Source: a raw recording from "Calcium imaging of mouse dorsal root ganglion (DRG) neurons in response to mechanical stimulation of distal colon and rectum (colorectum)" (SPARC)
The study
The authors image dorsal root ganglia (DRG, T12 to S1) ex vivo, still connected to the mouse colorectum, to characterise how colorectal afferents respond to mechanical and chemical stimuli and where their cell bodies lie.

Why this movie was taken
It is one of many recordings collected to survey responses across ganglia; nobody chose it for what it shows. It is the S1 DRG of a male mouse, 20.7 weeks, zymosan group. VGLUT2 sensory neurons express the calcium sensor GCaMP6f (brighter when calcium rises); widefield. The file name suggests graded colorectal distension (15 to 60 mmHg steps), but this is not certain and onset times are not recorded. Only a small share of the neurons serve the colon. Top: fluorescence, reduced in size. Bottom: same field, aligned, each spot's rise over baseline relative to its surroundings (black none, white 4%), lightly smoothed; field-wide changes are hidden, and movement, focus shifts or debris can light it up. Rings or crescents there during shifts are probably dust. 175 frames, 0 to about 35 s (timing from this mouse's other recordings), one in 12 kept, so brief events can be missed. Scale not recorded.

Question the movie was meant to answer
Do any neurons in this ganglion change their calcium signal during the recording, and if so, which, when and how?

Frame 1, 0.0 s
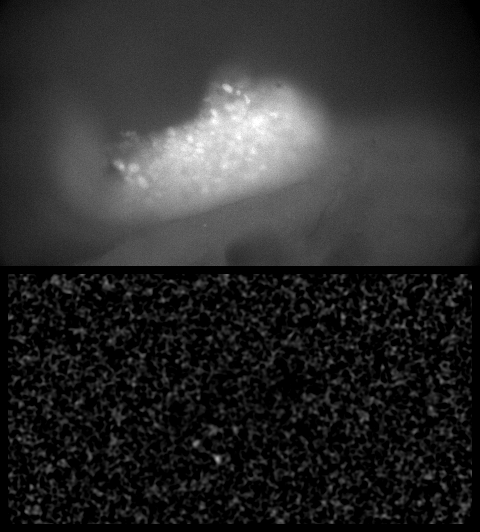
The S1 dorsal root ganglion holds the cell bodies of sensory neurons. Each sends one branch to peripheral tissue and another to the spinal cord, and only a small share of them reach the colorectum. In those afferents, stretch of the gut wall opens mechanically gated channels at the endings, and spikes travel along the axon towards the ganglion. Spikes that invade the soma open voltage-gated calcium channels, and GCaMP6f reports the calcium that enters, rising within a few hundred milliseconds and decaying more slowly as calcium is cleared. If this is a graded distension, thresholds should differ between neurons, and zymosan, used to provoke colorectal hypersensitivity, might lower some of them.

At the start the ganglion looks mostly quiet. Many VGLUT2 somata are visible as rounded bright bodies packed through it, with the most distinct ones along its thin end and upper edge. That brightness reflects reporter level, resting calcium and depth together, so it does not mark active cells. The relative-change map is mostly noise, apart from two small, faint spots within the ganglion's lower half, near its margin. These could be neurons with calcium already slightly raised, perhaps from spontaneous firing, but one frame cannot separate that from slight movement or noise.

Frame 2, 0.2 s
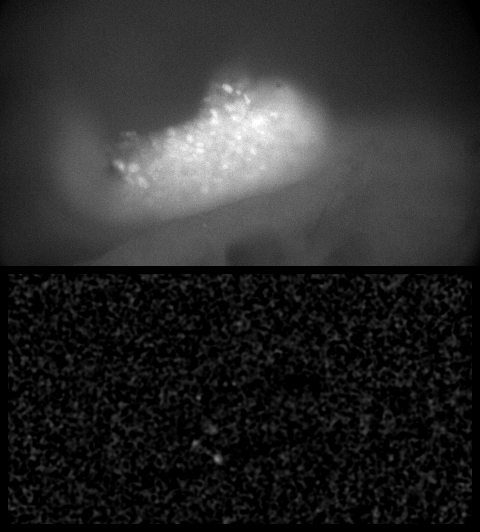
The ganglion stays mostly quiet over this fifth of a second, and no neuron shows a clear new calcium rise. The two small spots near its lower margin are still in the same places, slightly weaker, although the noise around them has changed. This makes random noise, left open in the first note, an unlikely explanation. The persistence fits two somata whose calcium was already slightly raised when recording began, perhaps from ongoing firing or an earlier burst still being cleared. These frames cannot tell the two apart, because GCaMP6f in these somata usually takes one to two seconds to return to baseline after firing (PMC6513768). A small, lasting focus offset could look the same.

A fainter, more diffuse patch just above them, towards the ganglion's middle, is slightly easier to see now. It is too weak to call a response, and its blur could mean a deeper cell or slight tissue movement. Nothing here suggests that a distension step has begun recruiting afferents.

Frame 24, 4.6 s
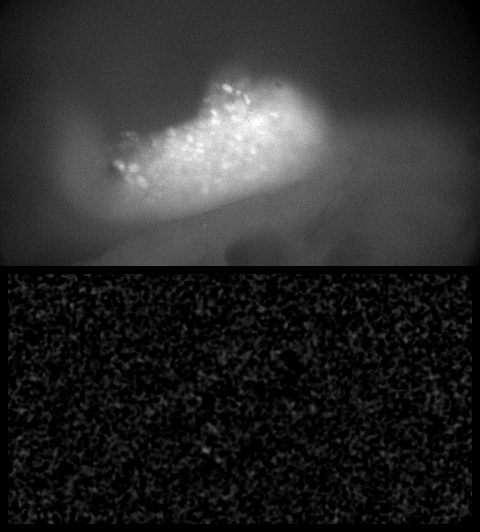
A few neurons near the lower margin appear weakly active, while the rest of the ganglion stays at rest. Of the two starting spots, the upper one fades within about 1.2 s. The lower one dips, returns by 2.4 s, peaks near 3.6 s at roughly 2 to 3% above its surroundings and is weak at 4.6 s. A single clearing transient should fall without returning, so intermittent low-rate firing in one soma suits it better.

From about 3.4 s a third spot appears between the two original positions and is slightly stronger at 4.6 s. It is not the lower spot displaced: both are present together from 3.4 to 3.8 s, they lie about two soma widths apart, and the ganglion moves by only a small fraction of a soma in this interval. A third, neighbouring neuron beginning to take up calcium is the simpler reading, though its signal is still only 1 to 2%. The diffuse patch above them stays weak.

The ganglion shows no sudden shift or change in brightness, so nothing suggests that the gut has been distended yet. These weak signals are therefore probably ongoing firing rather than an evoked response.

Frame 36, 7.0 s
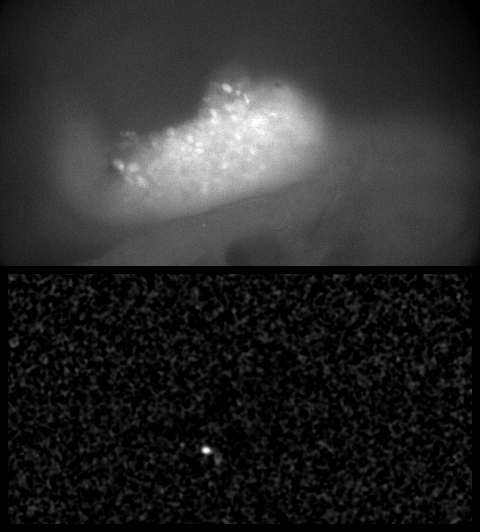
One neuron in the lower part of the ganglion now shows a clear calcium rise, the most convincing so far. The third spot, already weakly lit at 4.6 s, strengthens slightly to 5.4 s, dips by 6.2 s and then climbs within 0.8 s to about 5% above its surroundings at 7.0 s. Its active area is as wide as a single soma. A rise this fast fits a burst of spikes invading the soma, with calcium entry outpacing clearance. The lower starting spot reappears faintly beside it at 7.0 s.

Between 5.0 and 5.4 s the whole ganglion shifts sideways by a fraction of a soma and dims slightly, then holds its new position. A second distension recording of this ganglion shows a similar change at the same time, so this is probably the gut being distended and tugging on the attached tissue. The steep rise begins about a second after the shift is complete, and the tissue is still while it happens, so movement does not explain it.

The cell could be a colorectal afferent responding to stretch. However, its weak activity began before the shift, so firing that was already under way is at least as likely.

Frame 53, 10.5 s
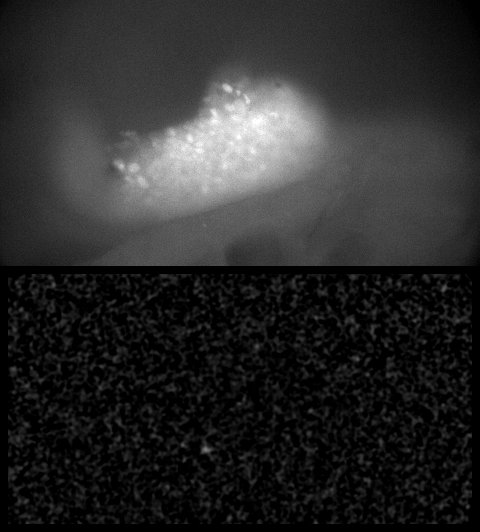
The candidate neuron stays active throughout this interval, with calcium rising and falling in two broad waves. Its signal peaks at 7.2 s, about 7% above its surroundings, drops to about a third of that at 8.0 to 8.2 s without reaching baseline, peaks again at 9.0 s and is still clearly raised at 10.5 s. Falls to half take about 0.5 to 1 s, which suits GCaMP6f, since in these somata it usually returns to baseline within one to two seconds (PMC6513768). Two bursts with a partial pause between them would do this.

The lower starting spot, just beside it on the margin side, lights up with it at 7.2 s and from 8.6 to 9.5 s, at about 2%. It fades by 9.9 s while the candidate remains strong, so it is a second neuron rather than the same soma shifting. A weaker spot toward the thin end is also faintly raised from about 9.3 s.

The ganglion holds still from 5.4 to 9.7 s while both waves rise and begin to fall, so movement is an unlikely cause. It shifts back near 9.8 s, about five seconds after the first shift, as the end of a five-second distension step would produce. The candidate was already declining by then. No wider recruitment appears.

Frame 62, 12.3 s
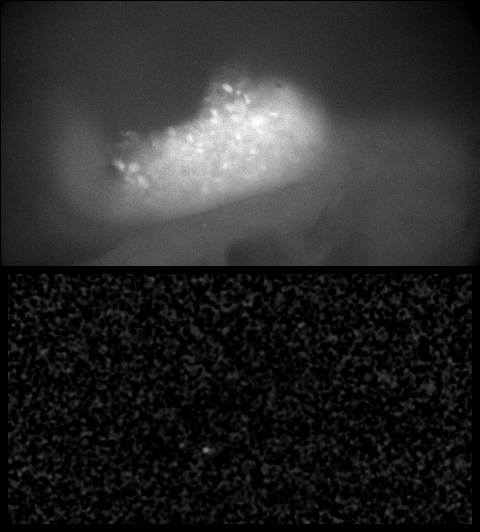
The candidate neuron's calcium declines further and then starts to rise once more. Its signal holds near its 10.5 s level until 10.9 s, falls by about half over the next half-second to a low at 11.3 to 11.7 s, and climbs again by 12.1 and 12.3 s. It does not quite reach baseline in between, so the soma is probably still clearing calcium from earlier spikes when the next few arrive. This pace is ordinary for GCaMP6f in a sensory soma. The gap between peaks is now longer than the 1.8 s between the first two, so the firing is irregular rather than rhythmic.

The ganglion shifts and dims again at about 11.5 s, as it did near 5 s, and the other distension recording does so too, so a second step probably begins here. The candidate was falling before this shift and turns upward only afterwards, from about 11.9 s. A response to stretch is possible, but one event cannot establish it.

The faint spot toward the thin end remains, just under 1% above its surroundings, and could be another weakly active cell. No group of neurons is recruited.

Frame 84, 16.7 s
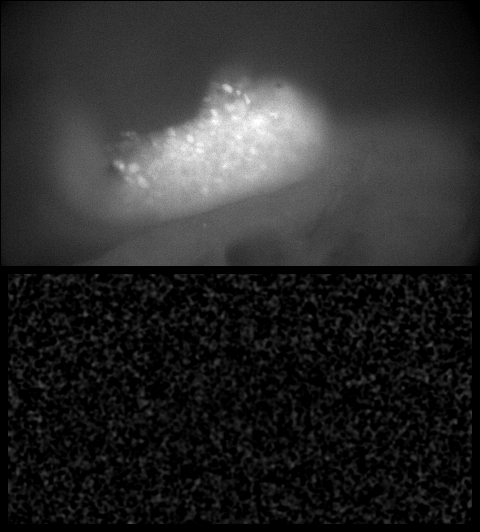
The candidate neuron fires one more burst and then goes quiet. Its signal peaks at 12.7 to 12.9 s, about 5% above its surroundings, falls to half in roughly 0.5 s and tails off to baseline by about 14.5 s. A fast fall with a slower tail is what calcium clearance in a soma should look like, and GCaMP6f in these somata usually recovers within one to two seconds (PMC6513768). The ganglion is nearly still during this burst, so a focus or position change is an unlikely source.

At 16.5 to 16.7 s the whole field starts to brighten again, about five seconds after the second shift, which fits the end of a second distension step. The candidate therefore fell silent while that step was probably still being held. A slowly adapting stretch-sensitive afferent should have kept firing, so the cell either adapts quickly or fires independently of the gut.

The faint spot toward the thin end fades after about 12.5 s. No other soma rises, and no afferent here shows a response maintained through the step.

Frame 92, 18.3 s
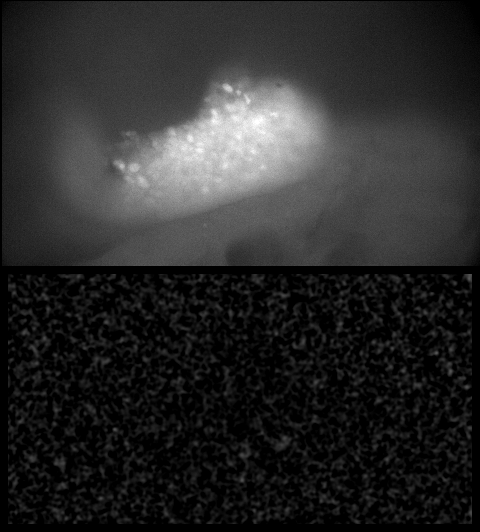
The ganglion passes through a pause between two probable distension steps, and the candidate neuron remains silent. The field sits in its shifted-back position from about 16.9 s, then moves and dims again at 17.9 to 18.1 s, as it did near 5 and 11.5 s. A third step probably begins here.

A small spot at the place of the upper starting spot rises briefly from about 17.5 s, reaches just over 1% above its surroundings at 17.9 s and is fading at 18.3 s. The same soma may be firing a few spikes again. The rise begins slightly before the tissue moves, but it peaks with the movement, so a false signal cannot be excluded.

At 18.3 s a faint, slightly elongated patch appears near the lower margin, toward the thick end, with a weaker compact spot beside it toward the thin end. Both are barely above noise and come just after the shift, so they are not yet responses. No group of afferents is visibly recruited.

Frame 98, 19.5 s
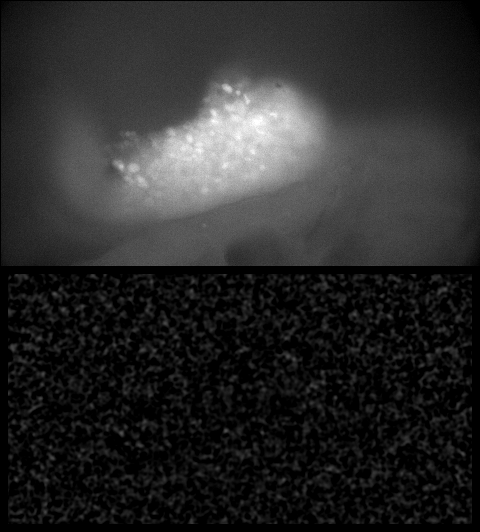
Most of the ganglion rests, but one compact site near the lower margin, toward the thick end, shows a weak rise. It strengthens from 18.3 s, peaks at 18.9 s and is nearly gone by 19.5 s. At roughly 1% above its surroundings it could be a few spikes letting calcium into one soma. It lies several soma widths from the earlier candidate, so it is a different cell. The same place also lights up intermittently in three other recordings of this ganglion, which favours a real neuron. However, it sits close to the ganglion's edge, where small shifts give false rises, so confidence is modest.

The elongated patch beside it, seen at 18.3 s, weakens by 18.7 s and is gone by 18.9 s. A brief focus change after the shift near 18 s explains that patch better than firing.

A very faint mark near the upper edge of the thick end, next to a dark speck in the raw fluorescence, is probably displaced dust. The candidate neuron stays silent. If a third distension step is being held, it has recruited no visible group of afferents.

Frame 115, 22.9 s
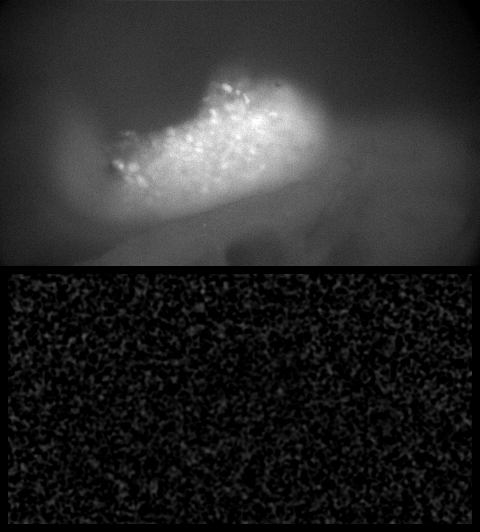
A weakly active site near the lower margin, toward the thick end, brightens twice more while most of the ganglion stays at rest. The place that rose at 18.9 s is faintly lit from 20.3 s, peaks at 21.3 s at 1 to 2% above its surroundings, fades by 21.9 s and returns from 22.3 to 22.7 s. Separate episodes, larger than those elsewhere along the margin, suit a soma firing a few spikes at a time, though its edge position leaves movement possible. The earlier candidate shows at most a very weak rise, under 1%, near 22.5 s.

A second, irregular signal appears at the bright somata of the thin end at 21.7 s, strengthens to about 22.5 s and is gone at 22.9 s. These cells lie beside a dark edge, and their signal ends exactly as the whole field shifts and brightens, so movement explains it better than firing.

That shift at 22.9 s comes about five seconds after the one near 18 s, so a third distension step probably ends here. It recruited no visible group of afferents.

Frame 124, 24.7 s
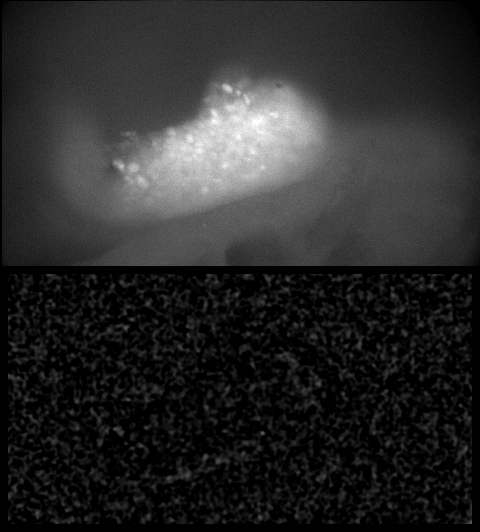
The ganglion's neurons stay at rest while the tissue sits in its shifted-back position; then at about 24.5 s the tissue moves again. At 24.7 s faint signals appear together as a broken band along the lower margin and an arc inside the thick end, with weaker marks at the thin end. Separate afferents firing should light compact somata, whereas a pattern following the ganglion's outline fits a shift or tilt. The raw fluorescence supports this: the field dims by almost 1% and somata toward the lower margin become crisper, as if brought into focus.

This is the fourth such change, after those near 5, 11.5 and 18 s, and the spacing of about 6.5 s is regular. Graded distension of the mouse colorectum has been delivered in five-second steps of increasing pressure (PMC6513768), and another distension recording of this ganglion shifts at the same times. The movement therefore probably marks the fourth step, with the gut pulling on the attached tissue, although pressure itself was not recorded.

The site toward the thick end that had brightened at 21.3 s is silent between the two shifts. Calcium rises that stand above the outline pattern would be needed to show recruitment.

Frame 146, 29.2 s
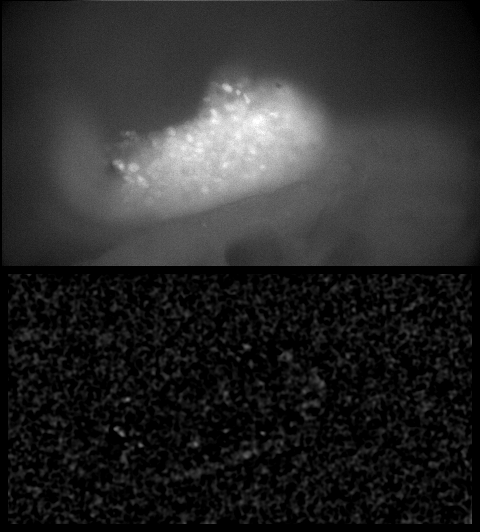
The ganglion holds its new position or focus through what is probably a distension step, and most of what lights up follows its outline. The broken band along the lower margin and the arc inside the thick end persist through 29.2 s. Several small spots join from about 25.5 s, mostly at sharply outlined somata of the thin end and along the upper edge, and one soma toward the lower margin of the thick half stays lit throughout. These coincide with crisp somata, where displacement alone gives a false rise, so they do not show firing.

Two sites behave differently. The compact site near the lower margin, toward the thick end, rises and falls at about 26.2, 27.2 and 28.9 s, the last reaching about 2% above its surroundings, while the band beside it stays much weaker and steadier. Bursts in one soma would fit, and since it also brightened near 19 and 21 s it could be a stretch-sensitive afferent, but it lies within the moving band, so this remains a guess.

The place of the upper starting spot brightens from about 28.6 s and is clear at 29.2 s. The earlier candidate neuron stays silent.

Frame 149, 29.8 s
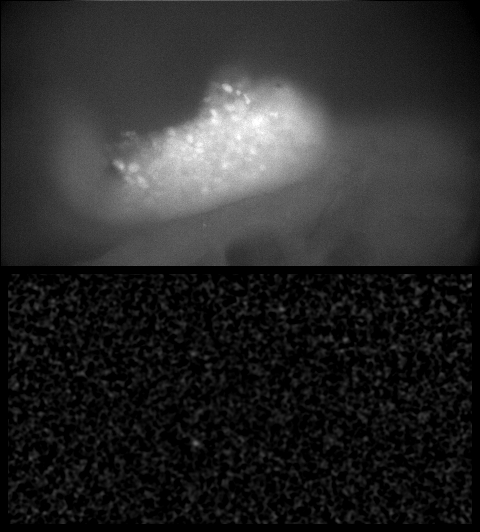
The ganglion moves back towards its earlier position, and one soma-sized spot in its lower part stays lit as everything else fades. The band along the lower margin, the arc in the thick end and the spots on the thin-end somata weaken together by 29.4 s and are essentially gone by 29.6 s. Calcium clearing from many somata should not end in such unison, so movement explains that pattern. The reversal comes about five seconds after the shift at 24.5 s, which fits the end of a fourth distension step.

The remaining spot is nearly steady from 29.2 to 29.8 s, at about 2% above its surroundings. It lies at the place of the upper starting spot from 0 s and about 1.5 to 2 soma widths from the candidate of 7 to 13 s, so it is a different cell from that candidate. Because it began before the tissue moved back and does not change as it does, a modest calcium rise from low-rate firing is the better reading. It began late in the step and outlasts it, so it does not follow pressure closely. No wider recruitment appears.

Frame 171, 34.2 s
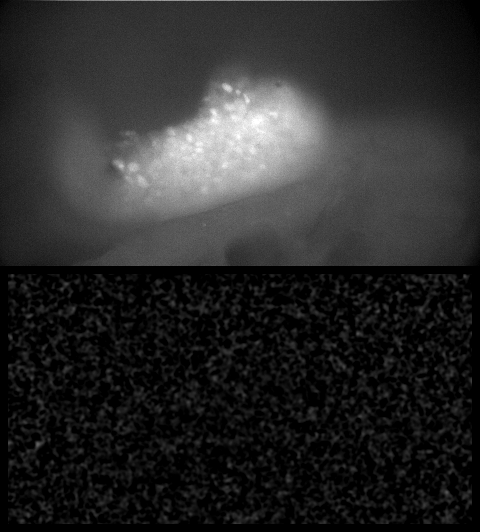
The ganglion returns to rest as its last active soma slowly clears calcium. The spot in its lower part falls gradually from 29.8 s to about 60% of that level at 30.4 to 30.6 s and then lingers near the detection limit, just under 1% above its surroundings. A gradual decline fits calcium clearance, perhaps with occasional further spikes, better than residual movement, since the tissue had already settled back by about 30.2 s.

No soma shows a new rise through 34.2 s, and there is no further lasting shift of the field, so distension has probably ended. The strongest evidence for an active neuron remains the candidate near the lower margin at about 6.5 to 14 s. It was busiest during the first probable step, gave one burst in the second and was essentially silent in the third and fourth. A stretch-encoding afferent should fire more, not less, as pressure climbs, so this pattern suits ongoing firing better, although a cell that fatigues is possible.

No group was recruited. Few or none of the somata in view may serve the colorectum, or their calcium rises may be too small or too deep to resolve, so the movie does not show that zymosan left thresholds unchanged.

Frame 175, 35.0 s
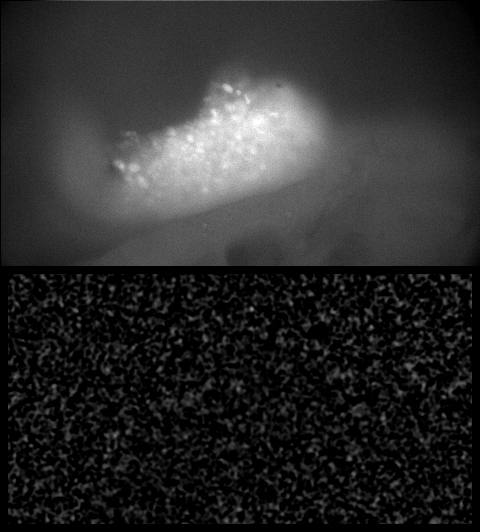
The ganglion ends the recording at rest: no soma shows a calcium rise between 34.2 and 35.0 s, and the candidate neuron near the lower margin stays silent. At 35.0 s the relative-change map becomes grainier everywhere, including beyond the ganglion, so this is measurement noise rather than many afferents firing. A faint patch at this moment lies outside the thick end, where no somata are visible, and is no more convincing than the noise around it.

Across the whole recording, then, one neuron changed its calcium clearly, in bursts from about 6.5 to 14 s. Two close neighbours, the two starting spots, changed weakly and at different times, and a fourth site toward the thick end is less certain. The tissue was still during the main bursts, and their falls are normal for GCaMP6f in a sensory soma, so local movement is an unlikely cause of the main signal. The remaining VGLUT2 neurons showed no resolvable response. Four regular shifts of the tissue probably mark the distension steps, but the candidate was active before the first and silent in the last two, so ongoing firing is more likely than a response to stretch.

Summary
The S1 ganglion holds the somata of sensory neurons, a small share of which serve the colorectum. Stretch of the gut wall should make those afferents spike, and spikes invading the soma let calcium in, which GCaMP6f reports. Most VGLUT2 neurons stayed at rest throughout. Two weak spots were present in the lower part of the ganglion at 0 s; the upper faded within about 1.2 s, and the lower came and went until about 9.7 s. A third soma between them brightened weakly from 3.4 s, rose steeply after 6.2 s to about 7% above its surroundings at 7.2 s, peaked again at 9.0 and 12.7 s and was silent by about 14.5 s. The upper spot returned at 17.9 s and from 28.6 s, fading gradually after 30 s. The ganglion shifted and dimmed four times, near 5, 11.5, 18 and 24.5 s, each for about five seconds, which probably marks the distension steps. The last shift also brought somata into sharper focus and lit the ganglion's outline falsely until about 29.4 s.

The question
Yes: one neuron clearly changed its calcium signal, and a few others probably did. The clear one, in the lower part of the ganglion, fired in bursts that peaked at 7.2, 9.0 and 12.7 s, with only partial recovery between the first two. Its falls to half took about 0.5 to 1.2 s, normal for GCaMP6f in these somata (PMC6513768), and the tissue was nearly still at each peak, so movement is an unlikely cause. Its two neighbours rose by only 2 to 3%: the lower at 0 to 4 s, 7.2 s and 8.6 to 9.5 s, the upper at 0 to 1 s, 17.9 s and 28.6 to 30.6 s. A fourth site toward the thick end rose by 1 to 2% at about 19, 21, 27 and 29 s, but it lies on the moving margin. The bands and thin-end spots at 24.7 to 29.2 s mostly reflect movement. No group was recruited and no response lasted through a step. The clear neuron was active before the first probable step and essentially silent in the last two, so ongoing firing fits better than pressure coding. The effect of zymosan cannot be judged from this movie alone.

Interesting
1. The three neighbouring somata, and the fourth site, also light up at irregular times in other recordings of this ganglion, under distension or fluid shear; the lower neighbour clearly so in only one. This suggests a small set of neurons with ongoing activity. S1 afferents driven by both stimuli were not found in an earlier survey (PMC6513768), which also argues against a purely evoked response. Confidence is moderate. Recording without any stimulus, then with lidocaine on the nerve, would test it.

2. The clear neuron and its lower neighbour partly rise together at 7.2 and 9.0 s. They might share input or be coupled: colonic inflammation in mice increases gap-junction coupling between satellite glia and, less often, between neurons (PMC4602093). This is a guess. Imaging with a gap-junction blocker would test it.

3. The tissue shifts are about 6.5 s apart, match a second distension recording, and are replaced by one long shift in the two shear recordings. The movement is fairly certain and its link to the gut stimulus likely, so shifts could serve to recover stimulus times. Recording gut pressure alongside would confirm this.

